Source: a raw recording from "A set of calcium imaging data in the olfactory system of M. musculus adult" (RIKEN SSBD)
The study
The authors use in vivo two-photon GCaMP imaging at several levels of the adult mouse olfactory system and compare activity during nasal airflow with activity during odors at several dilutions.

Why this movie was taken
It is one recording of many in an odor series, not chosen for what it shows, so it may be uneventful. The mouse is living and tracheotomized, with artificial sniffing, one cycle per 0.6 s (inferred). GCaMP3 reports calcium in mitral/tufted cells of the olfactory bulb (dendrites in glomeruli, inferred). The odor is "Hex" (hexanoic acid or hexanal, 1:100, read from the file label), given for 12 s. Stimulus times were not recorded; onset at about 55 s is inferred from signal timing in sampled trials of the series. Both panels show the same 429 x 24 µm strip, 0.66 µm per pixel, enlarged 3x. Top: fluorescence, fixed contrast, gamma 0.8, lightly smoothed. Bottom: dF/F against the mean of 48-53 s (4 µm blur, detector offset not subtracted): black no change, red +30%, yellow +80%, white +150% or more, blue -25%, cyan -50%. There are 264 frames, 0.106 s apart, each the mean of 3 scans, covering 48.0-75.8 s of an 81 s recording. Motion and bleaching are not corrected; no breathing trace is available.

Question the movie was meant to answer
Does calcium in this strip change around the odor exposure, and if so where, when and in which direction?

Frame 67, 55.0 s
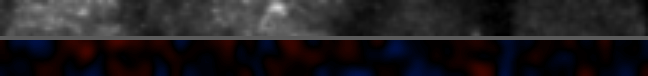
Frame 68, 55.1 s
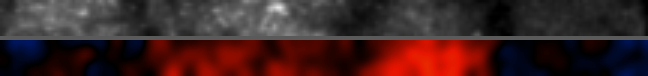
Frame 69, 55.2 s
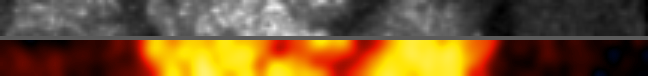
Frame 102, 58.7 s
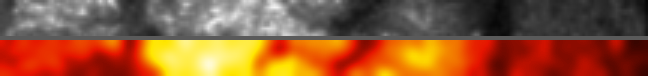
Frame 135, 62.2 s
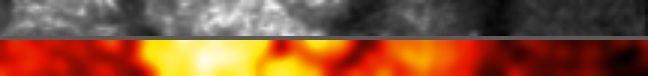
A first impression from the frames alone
The tuft that leads at onset also adapts most and is the one that restarts after offset. Seen: at 55.1 s the dim tuft is ahead (about 30%, against a weaker and patchier rise next door). It then falls from above 150% to about 50% within some 5 s, and later it alone restarts. The brighter tuft starts slightly later or more slowly, stays near 105-120%, and simply turns off. Established: higher-affinity inputs tend to respond earlier and to adapt more at high concentration. Inference: one property, a very sensitive receptor overdriven at 1:100, could explain early onset, deep adaptation and post-odor recovery together, with the odor passing back through this receptor's best range as it clears.

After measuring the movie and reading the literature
Glomerulus fades during strong odor, restarts after
In four of four recordings of one strip of mouse olfactory bulb, one glomerulus answers a strong odor hugely, fades to about a quarter within seconds, misses one sniff when the odor stops, and then alone pulses strongly with each sniff until the clip ends eight seconds later, but it is not reliably earlier than its neighbour at the start.

What could not be tested comes first. The idea that a very sensitive receptor explains everything needs a dilution series, and all four available movies are 1:100. Odor concentration was not recorded. All movies show the same strip, so the count is four trials of one glomerulus.

Seen: in 4 of 4 trials the dim inner tuft of mitral/tufted dendrites responds strongly, then fades with a time constant of 1.5-1.7 s to 0.25-0.28 of its early level, while its bright neighbour keeps 0.76-0.84. When the odor ends it misses one sniff, falling to 19-29% of its late-odor mean, which is still above baseline. It then restarts. The first pulse only matches those in late odor; by the third to fifth they are twice as large. The mean at 69-72 s is 2.2-2.5 times late odor, against 0.11-0.16 for the bright tuft, and it is still pulsing when the clip ends. Drift, duplicates, clipping and choice of region do not explain this. Averaging three scans blurs timing to about 0.1 s but cannot make changes lasting seconds.

Not upheld: the lead. The dim tuft crosses a fixed dF/F of 1.0 first in 4/4, but the bright tuft reaches half its own peak first in 4/4, and at 25% they differ by at most 8 ms. Sniff phase puts the dim tuft ahead in early odor and behind in steady odor, each 4/4. A dim baseline inflating dF/F is the likely reason. 'Adapts most' also needs narrowing: the right outer tuft fades more in the main movie, and in 3 of 4 movies an outer tuft fades about as deeply without restarting.

Inferred: the dim tuft is over-driven at this dose, by sensory adaptation or block, bulbar inhibition, or both, and leftover odor falls back into its effective range. A sniff-locked tail in the bright tuft, strongest away from the dim one, suggests odor is still arriving. The missed sniff is not predicted without an extra delay. The right tuft's bump at offset, in 3 of 4 trials and absent on the left, leaves room for release from inhibition.

The nearest opened paper, PMC11908152, reports that sensitive glomeruli often respond less to stronger odor, but says this is not rapid adaptation. PMC8059884 shows input becoming strongly adapting at higher concentration. The restart was not found in passages read, but likely earlier reports and the source paper could not be read. This is a new case of a known kind.

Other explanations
1. Release from lateral inhibition when neighbours stop. For: the dim tuft restarts as the bright one falls; the right tuft bumps at offset in 3/4. Against: left tuft shows no bump (0/4); 8 s of sniff-locked pulses still needs continuing input. About 20% as sole cause; may contribute.
2. Off-response or circuit afterimage without residual odor. For: only one tuft restarts. Against: strong sniff locking and the bright tuft's residual tail; airflow before odor gave the dim tuft only 0.04-0.06 modulation. About 12%.
3. Contaminant or valve-switch odor to which only this tuft is tuned. No delivery record. About 7%.
4. Movement, clipping, spill or indicator saturation as the cause of the restart. Movement shifts of 0-8 px against a tuft over 80 px wide, no duplicates, same in all sub-regions. Below 1%. Indicator saturation may flatten the first 2-3 s and so understate the peak and the adaptation.
5. Display scaling as the cause of the apparent lead: same absolute dF on a dimmer baseline gives larger dF/F. About 80%.

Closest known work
Nearest opened: PMC11908152 (2025 preprint). Same: M/T glomeruli responding less at high concentration, more so when more sensitive; modelled by receptor saturation plus lateral inhibition. Differs: compares doses, says the drop is not rapid adaptation, and no post-odor restart in the passages read.
PMC8059884 (opened). Same: glutamate input goes from steady sniff-locked to highly adapting as concentration rises; some signals return slowly after offset. Differs: 2-4 s odors, no restart in the passages read.
PMC9352350 (opened). Glomerular sensitivity maps; rare decline before offset, presumed sensory adaptation; no restart in the passages read.
PMC6666444 (Lecoq 2009) and PMC3761593 (Patterson 2013, odor afterimage): not open, seen only as citations; the second is the likeliest prior report of post-odor activity.
Left as possibly new: fade, one missed sniff, then a larger sniff-locked train in the same glomerulus, shown for one glomerulus.

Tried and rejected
Onset lead by fraction of own peak, fixed dF/F, absolute dF and sniff phase: conflicting, so dropped. My own earlier wording of a 'near-silent' gap: withdrawn, the minimum is 19-29% of late odor. My earlier 'right bump in 4/4': corrected to 3/4. 'Adapts most': narrowed to 3/4 against the right tuft. Optical spill from dim to bright as the source of the bright tail: rejected by distance. Drift, duplicates, clipping, sub-region choice: do not explain the restart. Excerpting: the clip ends at 75.8 of 81 s, so it hides the train's end but cannot create it. Averaging three scans limits latency to about 0.1 s and cannot create a change lasting seconds. A failed registration attempt was redone.

